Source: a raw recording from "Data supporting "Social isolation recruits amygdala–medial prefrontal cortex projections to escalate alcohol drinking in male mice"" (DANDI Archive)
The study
The authors image neurons of the basolateral amygdala or medial prefrontal cortex in male mice, before or during social isolation, in a cued two-bottle drinking task and a resident-intruder task. It asks how isolation and the amygdala-prefrontal pathway affect alcohol drinking and neural responses to alcohol and social contact.

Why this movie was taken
It is one trial (18 of 30) of many recorded sessions, not chosen for what it shows. Mouse Cohort13b-M3-3, before isolation, moves freely; prelimbic cortex is imaged by one-photon miniscope through a GRIN lens. GCaMP7f brightens when a neuron is active. Left: background-filtered fluorescence. Right: each pixel minus its 25th percentile in the clip (a difference, not dF/F). A cue light at 9.8 s signals about a minute of access to 15% alcohol and water. Amygdala axon terminals are stimulated optogenetically on this trial; light times are not stored. Recorded licks: water at 13.2-13.3 (two), 37.5, 54.5 and 57.3 s; no alcohol. The clip runs 0-59.7 s in 200 frames, about 0.3 s apart, each averaging 3 raw frames. Contrast is fixed; scale is not recorded. The stored movie is 8-bit and looks band-pass filtered; motion and bleaching were not corrected, and the picture may be rotated or mirrored.

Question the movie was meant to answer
Does prelimbic fluorescence change during a cued drinking trial with amygdala terminal stimulation, and if so, where and when?

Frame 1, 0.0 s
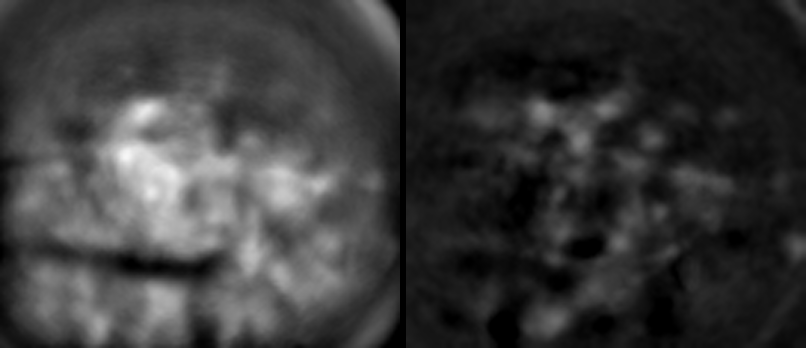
Prelimbic neurons sit under the GRIN lens in a mouse free to move, and GCaMP7f reports their spiking indirectly: action potentials open voltage-gated calcium channels, calcium binds the sensor, and fluorescence rises quickly and then decays over a good part of a second or more. The filtered view mixes resting sensor, out-of-focus cells and neuropil into a bright patchwork, crossed by a dark band that is probably a blood vessel, where haemoglobin absorbs the light.

In other work, basolateral amygdala axons release glutamate in this area, exciting pyramidal cells and also interneurons that inhibit their neighbours. Stimulating those terminals could therefore raise activity in some cells and lower it in others, while the cue, approach and licking may recruit their own ensembles.

The mouse is now almost 10 s before the cue, and the network is already modestly and unevenly active. In the difference view, several compact, roughly cell-sized spots above the vessel, and one or two near the edges, sit above their own low baseline, which fits sparse spontaneous firing in scattered neurons. The dark patches beside them are regions at or below that baseline; filtering and small brain movements can deepen them, so they are not evidence of inhibition. One frame cannot separate transients from slow drift.

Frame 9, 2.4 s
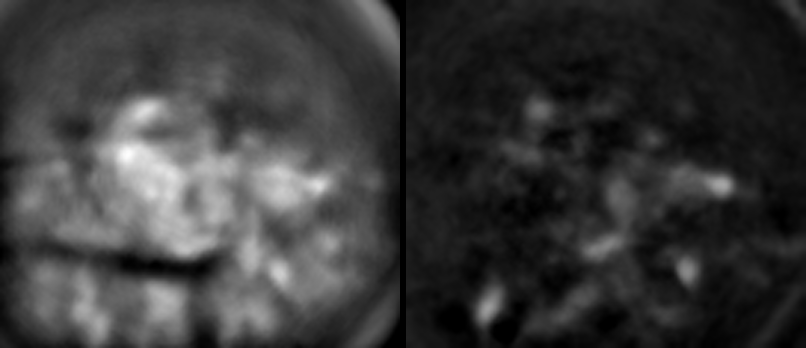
Activity passes from one sparse set of prelimbic neurons to another, well before the cue. Between 0.3 and 0.9 s, three widely separated, roughly cell-sized sources brighten: one well beyond the vessel's blunt end, at the far side of the bright tissue there, one below the vessel, and one just beyond that end. All three are still bright at 2.4 s. A single calcium transient should be fading by then, so these cells probably kept firing in bursts. Meanwhile most of the spots active at the start, above the vessel, dim, as expected when firing stops and calcium is cleared.

The near-shared onset suggests common drive, perhaps from the mouse's own movement or arousal. Amygdala terminal stimulation cannot be tested without light times. The streak appearing beside the vessel tip by 2.1 s is less secure: faint lines along the vessel suggest slight brain motion, which could also uncover brighter tissue there.

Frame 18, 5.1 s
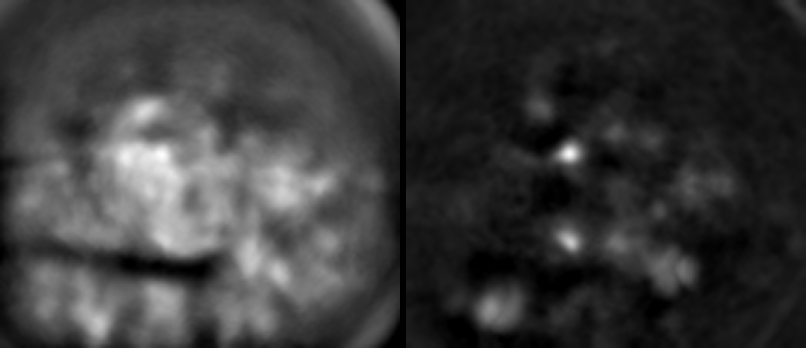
Prelimbic activity passes to yet another small set of cells, still before the cue. Two compact, cell-sized sources switch on in the bright cluster above the vessel. The upper one is barely detectable at 3.6 s, clear at 4.2 s and still brightening at 5.1 s; the lower one, near the vessel, is clear by 4.2 s and levels off by 4.8 s. GCaMP7f responds to a brief burst within a few tenths of a second, so the upper cell's climb of over a second suggests repeated spikes adding calcium faster than it is cleared.

Meanwhile the source well beyond the vessel tip fades steadily, as expected when firing wanes. The streak by the vessel tip becomes a rounded patch, peaks around 3.3-3.6 s and declines, so it now looks more like activity than motion alone. The broader glows below the vessel and just beyond its tip at 4.8-5.1 s could be neighbouring cells or a small tissue shift. This patchy turnover fits spontaneous or behaviour-related firing; stimulation remains untestable.

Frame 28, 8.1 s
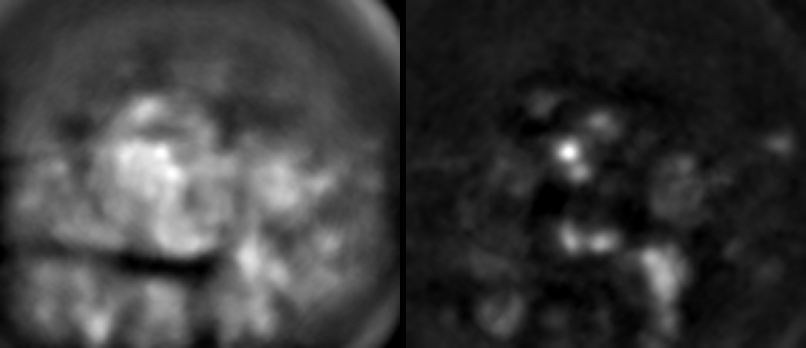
The prelimbic network now adds active cells while keeping some earlier ones, still before the cue. The upper cell of the cluster stays bright throughout, about four seconds after it switched on. That is too long for one brief GCaMP7f transient, so it is probably still spiking repeatedly. The lower cell dims only slightly, while its neighbour along the vessel climbs from about 7.2 s until it is nearly as bright. At 8.1 s a small source appears beside the upper cell, suggesting a separate neuron just starting to fire.

The glow beyond the vessel tip brightens by 6.0 s and holds until 7.5 s, then dims and stretches. It outlasts the motion streaks at 5.7 s, so activity, probably from several overlapping cells or neuropil, now explains it better than tissue shift. The patch below the vessel fades. Local excitation, behaviour or amygdala input could each recruit these cells; the darker gap between the persistent pair does not establish inhibition.

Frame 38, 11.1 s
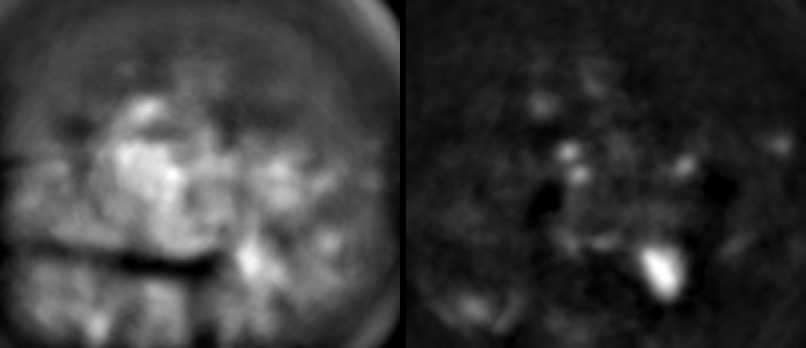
The prelimbic network shifts its activity around the cue at 9.8 s: cells active beforehand wind down while a group beyond the vessel tip fires hard. That group dims slightly until 9.6 s, starts climbing by 10.2 s, is clearly brighter at 10.5 s and is by far the strongest source at 11.1 s. The continued climb suggests sustained spiking, probably by several overlapping cells. A small source above it also re-emerges by 10.2 s and grows.

The onset fits a cue response, but this group was already active earlier, so one trial cannot exclude coincidence, movement or amygdala stimulation. The rise is local, which argues against stray light or general brightening.

The small source noted at 8.1 s was indeed a separate neuron: it peaks near 8.7 s, nearly matching its upper neighbour. Both then fade over more than two seconds, as do the pair along the vessel. Because this decline begins before the cue, waning firing explains it without cue-driven inhibition.

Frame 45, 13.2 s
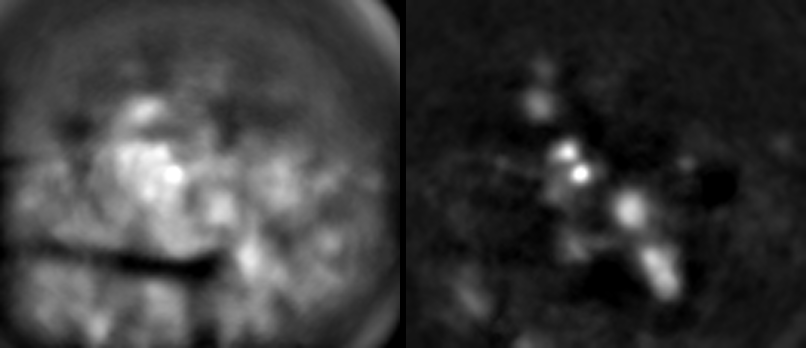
Prelimbic activity spreads to a new set of cells in the seconds before the mouse licks water, while the group that fired around the cue winds down. That group beyond the vessel tip dims steadily from 11.4 s and resolves into two overlapping lobes, supporting the idea of several cells, and the small source above it fades too. At the cluster's upper edge, another source reaches a plateau by 11.7 s, holds it for about a second and wanes after 12.6 s.

The neighbouring pair in the cluster, probably the cells active at 8.7 s, fires again in sequence: the lower cell jumps between 12.0 and 12.6 s, the upper one from 12.9 s. Such staggered onsets argue against a shared artefact. Between them and the vessel tip, a broad glow at 11.7 s condenses into a rounded source that brightens until 13.2 s, perhaps neuropil followed by somatic firing.

These rises begin before the 13.2 s lick, so licking cannot have triggered them. Approach or anticipation could, as could amygdala stimulation or spontaneous turnover.

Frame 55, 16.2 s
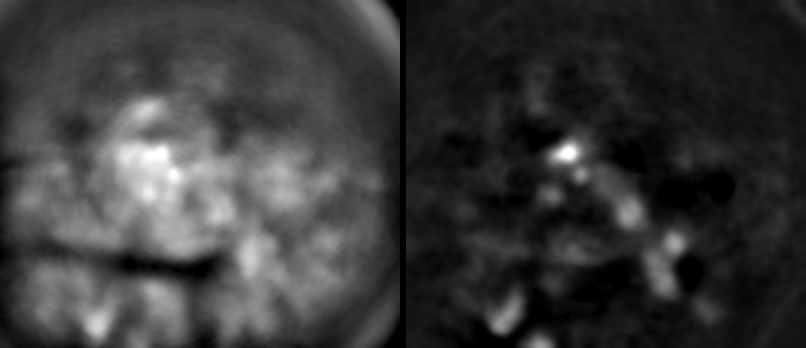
After the two water licks, prelimbic activity spreads into several small sites in turn rather than rising everywhere. A source beside the active pair, only a diffuse glow at 13.2 s, condenses by 13.8 s, peaks near 14.1 s and fades to about half by 15.9-16.2 s, slower than a single spike's transient, so a burst probably drove it. Below the vessel, a curved source and another near the field edge are clear by 14.7 s and stay bright. A compact cell beside the group beyond the vessel tip is faint at 14.7 s, peaks near 15.6 s and dims slightly.

The pair now separates: the lower cell decays steadily while its upper neighbour stays bright for three seconds, so it probably keeps spiking. The rounded source also wanes, but by 14.7 s a broad band joins it to the cluster, too long for one soma; neuropil or defocused cells probably contribute.

The scattered onsets, up to two seconds after licking, fit consumption, later movement or ongoing turnover; they do not show lick-locked or stimulation-driven firing.

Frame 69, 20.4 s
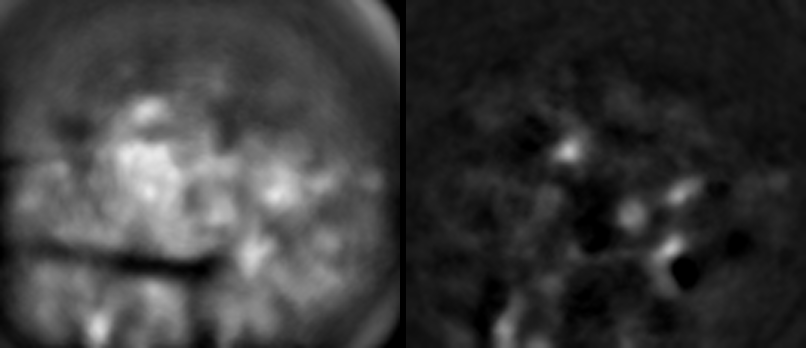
Prelimbic activity now moves from the bright cluster toward cells beyond the vessel tip, with no licks recorded since 13.3 s. In the cluster, the upper cell stays near its peak until about 16.8 s, then declines slowly but remains visible at 20.4 s. From 16.5 s the signal also spreads to one side as an adjoining source brightens there, and its centre shifts that way, so the more than seven seconds of signal probably combine slowing spikes in the first cell with a neighbour's firing. Its lower neighbour fades almost completely by 18.9 s.

The band beside it also fades while the rounded source persists, so these were separate signals, and the rounded one is probably a soma or a few overlapping cells. Beyond the vessel tip, the compact cell dims until about 17.1 s, then the same spot brightens and elongates, strongest around 18.9-19.8 s, suggesting renewed firing or a neighbour joining. Above it, a new source is faint from 18.3-18.9 s, clear at 19.8 s and brighter at 20.4 s; the filtered fluorescence brightens there too.

Lines along the vessel indicate slight motion, which may exaggerate the elongation, but the staggered onsets favour local activity. Behaviour, recurrent excitation or amygdala stimulation could drive it.

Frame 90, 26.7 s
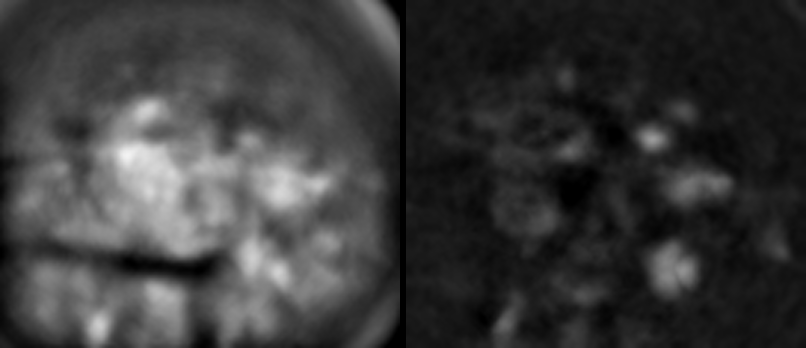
Prelimbic activity turns over again while no licks are recorded, ending with renewed firing beyond the vessel tip. The rounded source fades into its surroundings by 25.8 s. A compact cell between the cluster and the group beyond the tip is absent at 22.5 s, clear at 23.4 s, peaks near 24.0 s and is still bright at 26.7 s; it also stands out in the filtered fluorescence, so it is probably a neuron firing repeatedly. The cluster's upper cell dims until 23.4 s, then a broader signal there from 24.0 to 25.8 s suggests renewed firing or its neighbour joining.

Beyond the tip, the site that was dark at 20.4 s is a bright lobe by 26.7 s, beside a larger lobe that grew from 24.6 s. That dark spot was therefore probably a neuron in a quiet spell, though silence need not mean inhibition.

A source on the vessel's edge rises from 21.9 s, is brightest at 22.5-23.1 s and decays by 25.8 s. Streaks at 21.6 and 24.6 s indicate motion, but it is too slight to account for this smooth rise and fall, so activity is likelier. The staggered timing shows no single network-wide response, but stimulation of a few cells remains possible.

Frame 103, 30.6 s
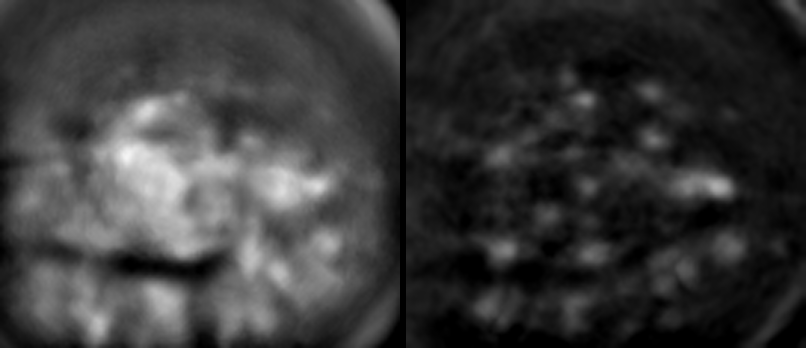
The prelimbic network shifts from a few strong sources to many weaker ones, its broadest recruitment so far, without recorded licks. A source on the vessel's edge near its tip rises first, clear at 27.3 s and strongest around 27.9-28.8 s. A small cell above it is clear by 27.9 s, and by 28.8 s several compact, cell-sized sources have appeared across the cluster and its edges. One below the vessel peaks near 29.4 s and has halved by 30.6 s, among the quickest fades here, like a brief burst, while one farther beyond the tip builds until 29.4-30.0 s, suggesting repeated spiking.

Meanwhile the smaller lobe beyond the tip peaks near 27.3 s and then both lobes fade, probably as firing wanes. Well beyond the tip, the source first active at about 1-3 s fires again from 29.4 s and is the strongest in the field by 30.6 s. The clustered onsets suggest shared drive from arousal, movement or amygdala terminals, but not a single synchronous response. A focus shift might reveal some cells, though their differing time courses favour activity. Streaks and the brighter lens rim at 30.6 s indicate motion, so the faintest last changes are less secure.

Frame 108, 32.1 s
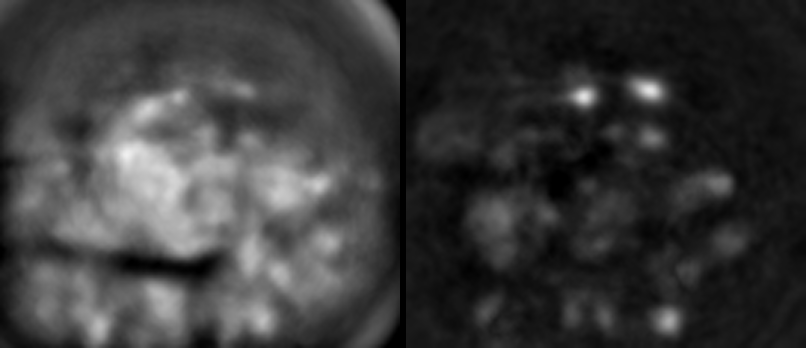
Prelimbic activity narrows from broad, weak recruitment to a few strongly active cells, still more than five seconds before the next recorded lick. At the cluster's upper edge, a compact cell already weakly active at 30.6 s climbs steadily to 32.1 s, suggesting repeated spikes that add calcium faster than it is cleared. Its neighbour toward the vessel-tip side stays dim until 31.2 s, then rises steeply and appears in the filtered fluorescence too, as expected for a burst. A third cell, across the vessel near the field edge, starts by 30.9 s and levels off by about 31.5 s.

These cells keep or gain signal as the lens-rim streak fades, so activity explains them better than motion. Several weaker sources near the vessel dim, so motion may have inflated the earlier breadth. A glow wider than one soma spreads above the vessel, away from its tip, by 31.2 s, probably neuropil or defocused cells. The staggered onsets in separate places could reflect behaviour, amygdala input or local excitation.

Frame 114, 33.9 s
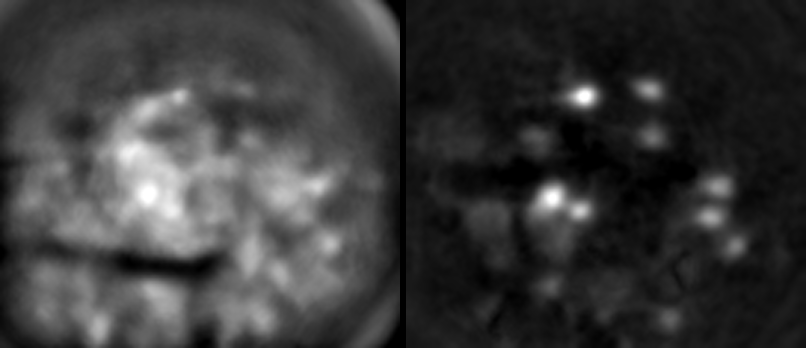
Prelimbic activity moves into the core of the bright cluster above the vessel, where two adjacent neurons start firing in sequence, still over three seconds before the next recorded lick. The first shows a faint rise at 32.4 s and climbs until 33.9 s, brightening in the filtered fluorescence too, so it probably fires repeatedly. Its neighbour appears at 33.3 s and is still rising. This order could reflect local excitation, but shared input reaching cells with different thresholds would look the same.

Beyond the vessel tip, a separate compact cell starts faintly at 32.4-32.7 s, is clear by 33.0 s and nearly levels off by 33.3 s beside one already active. It holds that level to 33.9 s instead of decaying, so some spiking probably continues. Meanwhile the two upper-edge cells part ways: one stays bright, while the one on the vessel-tip side fades, as does the cell across the vessel, fitting calcium clearance after firing wanes. These opposite changes argue against a field-wide focus shift; amygdala stimulation remains possible but untestable.

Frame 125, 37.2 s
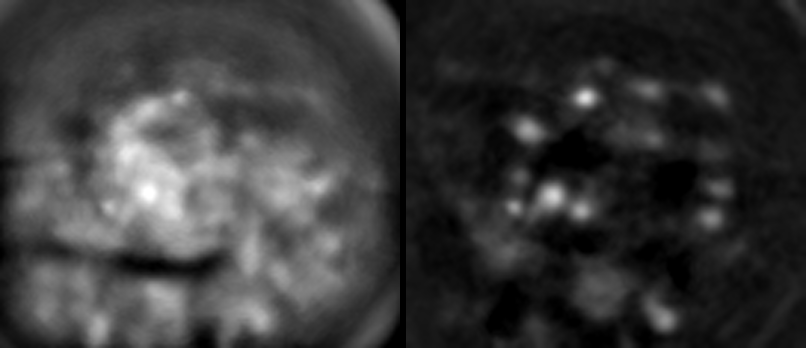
The prelimbic ensemble hands over from the cluster's core pair to cells on its flank, just before the 37.5 s water lick. The first core cell peaks around 34.5-35.1 s and then declines slowly. Its neighbour catches up within about half a second, holds until about 36.0 s and then falls faster: by 37.2 s it has lost about 40% of its peak, the first cell about 20%, as calcium clears after firing wanes. The cells overlap but rise and fall at different rates, so they probably received related but not identical drive.

On the flank away from the vessel tip, a small source is visible by 36.0 s. A compact cell appears at 36.3-36.6 s beside an older, diffuse glow, and a third source lower down sharpens by 37.2 s, when it also shows in the filtered fluorescence. Below the vessel tip, near the field edge, a source jumps between 34.5 and 35.1 s and stays bright, probably the cell that had faded earlier.

These rises precede the lick, fitting approach or anticipation, though turnover or amygdala stimulation would look alike. Lens-rim streaks at 35.4 and 37.2 s indicate motion, making the faintest changes less secure.

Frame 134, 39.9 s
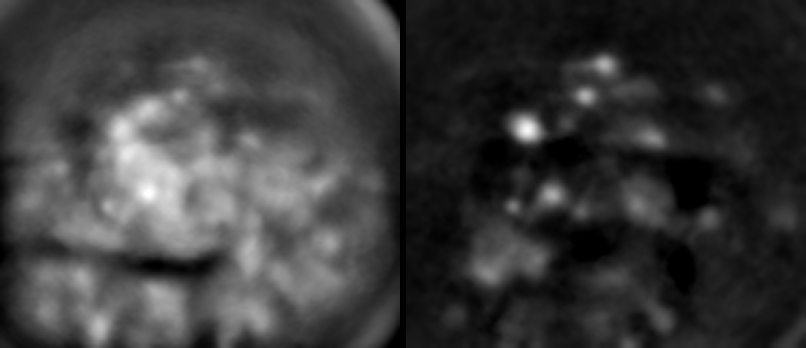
Around the single water lick at 37.5 s, prelimbic activity concentrates in one strongly firing neuron while most other active cells wind down. This cell, on the cluster's flank away from the vessel tip, was already active at 37.2 s, brightens to about 38.1-38.4 s and stays near that level. The sustained signal suggests repeated spiking. Licking may have strengthened its firing but did not start it.

The core pair separates: one neuron dims and then holds, while its later-starting neighbour nearly disappears, so their firing is not locked together. Cells beyond and below the vessel tip also fade, fitting calcium clearance. A small cell above the cluster's upper edge emerges by 39.0 s and strengthens as its neighbour declines, also appearing in the filtered fluorescence.

Two broad glows grow later: one along the vessel from 38.1 s, the other between cluster and tip by 39.6 s. Neuropil or defocused cells are likely, though motion could contribute along the vessel. The mixed rises and falls show no uniform lick response; stimulation remains untestable.

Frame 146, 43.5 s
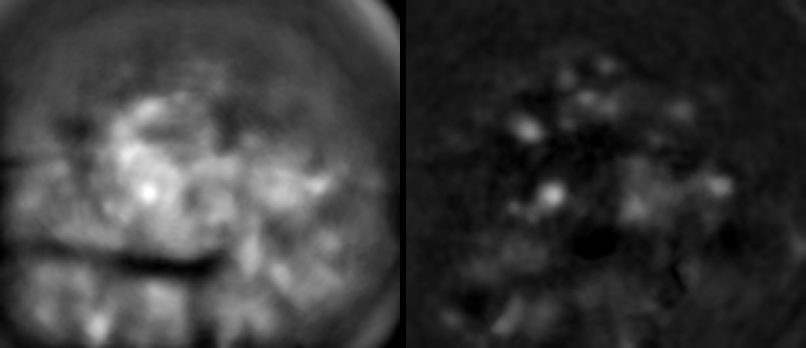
Prelimbic firing shifts back to a core neuron of the cluster, then subsides across most of the field, with no licks recorded since 37.5 s. The surviving member of the core pair jumps between 39.9 and 40.5 s, peaks near 40.8 s and fades slowly. This fresh rise on remaining signal suggests a new burst, followed by weaker spiking as calcium clears. The flank neuron that dominated around the lick peaks at 40.2 s and dims from 40.5 s, just as the core neuron jumps. It takes about three seconds to halve, against little more than one for the quickest fades in this field, so its firing probably tapered. Cells at the upper edge also wane.

The glow between cluster and vessel tip becomes almost ring-shaped by 41.1 s, then loosens. It is wider than the compact cells, which favours several defocused cells or neuropil. Farther beyond the tip, a source is faint at 42.3 s and clear at 43.5 s, in the filtered fluorescence too, so another neuron is probably starting to fire.

These opposing time courses argue against a uniform focus shift; stimulation remains untestable.

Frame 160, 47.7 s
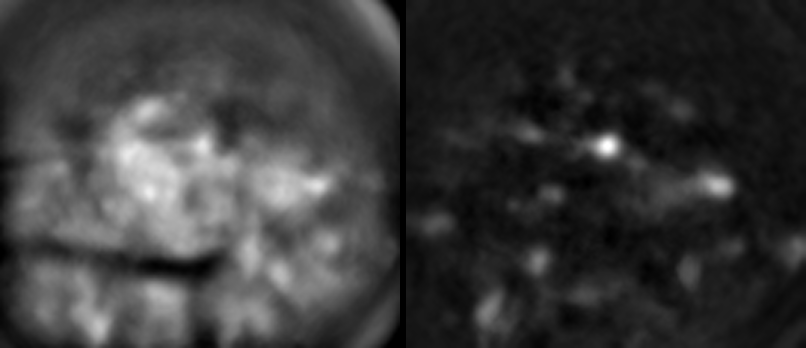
Prelimbic activity leaves the cluster's core and moves to two neurons nearer the vessel tip, almost seven seconds before the next recorded lick. The source starting at 43.5 s farther beyond the tip brightens to about 44.7-45.0 s, loses nearly half its signal by 47.1 s and rebounds by 47.7 s, which fits two bursts. On the cluster's tip-facing flank, a cell absent as a compact source at 46.2 s is clear by 47.1 s and the brightest by 47.7 s, in the filtered fluorescence too, which fits a strong burst.

Meanwhile the core neuron and the older flank cell fade over several seconds, longer than clearance alone should take, so their firing probably tapers. Inside the broad glow between cluster and tip, a rounded source stands out briefly at 45.6 s, supporting a contribution from at least one cell.

A spot over the vessel rises smoothly to 46.2 s and then fades. Dark and bright bands there change from 45.0 s, showing motion, but the spot does not follow those jumps, so activity or altered blood absorption explains it better. The flank cell's late, local onset argues against a uniform response; stimulation remains untestable.

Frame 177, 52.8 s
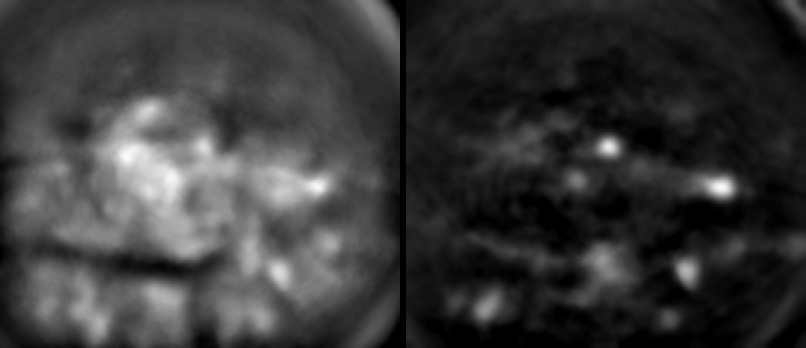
Prelimbic firing stays strongest in the two neurons already leading, while other cells join around them, all before the 54.5 s water lick. The tip-facing flank cell strengthens until about 48.9-49.5 s, then takes almost four seconds to halve. One transient should clear faster, so its spiking probably tapers. The cell beyond the vessel tip stays bright and is slightly stronger by 51.9-52.8 s, so its firing outlasts its partner's and the two are not locked together.

Below the vessel, a source at the site active near 2 s climbs to a strong peak at 48.6-49.2 s and fades only gradually. Beside the flank cell, a compact neuron is clear by 50.4 s, peaks near 51.0 s and then weakens. A cell near the field edge below the tip follows a similar course from 49.5 s, as after short bursts. Between the tip and that edge, another cell sharpens by 52.8 s, also in the filtered fluorescence.

The broad glow growing over the vessel's blunt end since 48.6 s follows small vessel movements closely, so motion contributes; defocused activity or reduced blood absorption may add to it. Nothing here isolates stimulation.

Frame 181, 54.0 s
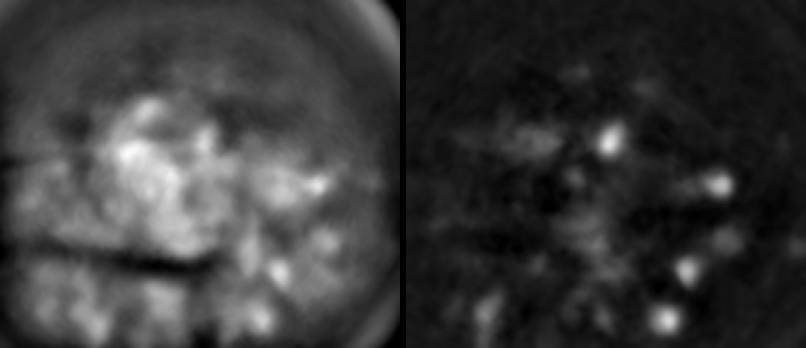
Prelimbic activity now gains a strongly firing neuron just before the 54.5 s water lick, while one of the two leading cells winds down. The newcomer, near the field edge below the vessel tip, is faint at 52.8 s, clearly brighter by 53.1 s and close to its peak by 53.7-54.0 s, in the filtered fluorescence too. It is probably the edge cell active around 49.5 s, firing again. Its rise over about a second suggests several spikes and begins more than a second before the lick, so licking did not trigger it; approach or stimulation could have.

The leader beyond the tip dims steadily, as expected when spiking falls, whereas the flank cell persists and looks elongated at 54.0 s because signal grows on the side away from the vessel, probably a neighbour joining. Between the fading leader and the cell that sharpened by 52.8 s, a diffuse source grows, probably defocused activity. The glow over the vessel's blunt end weakens and shifts as the lines along the vessel vanish, strengthening the case for motion there.

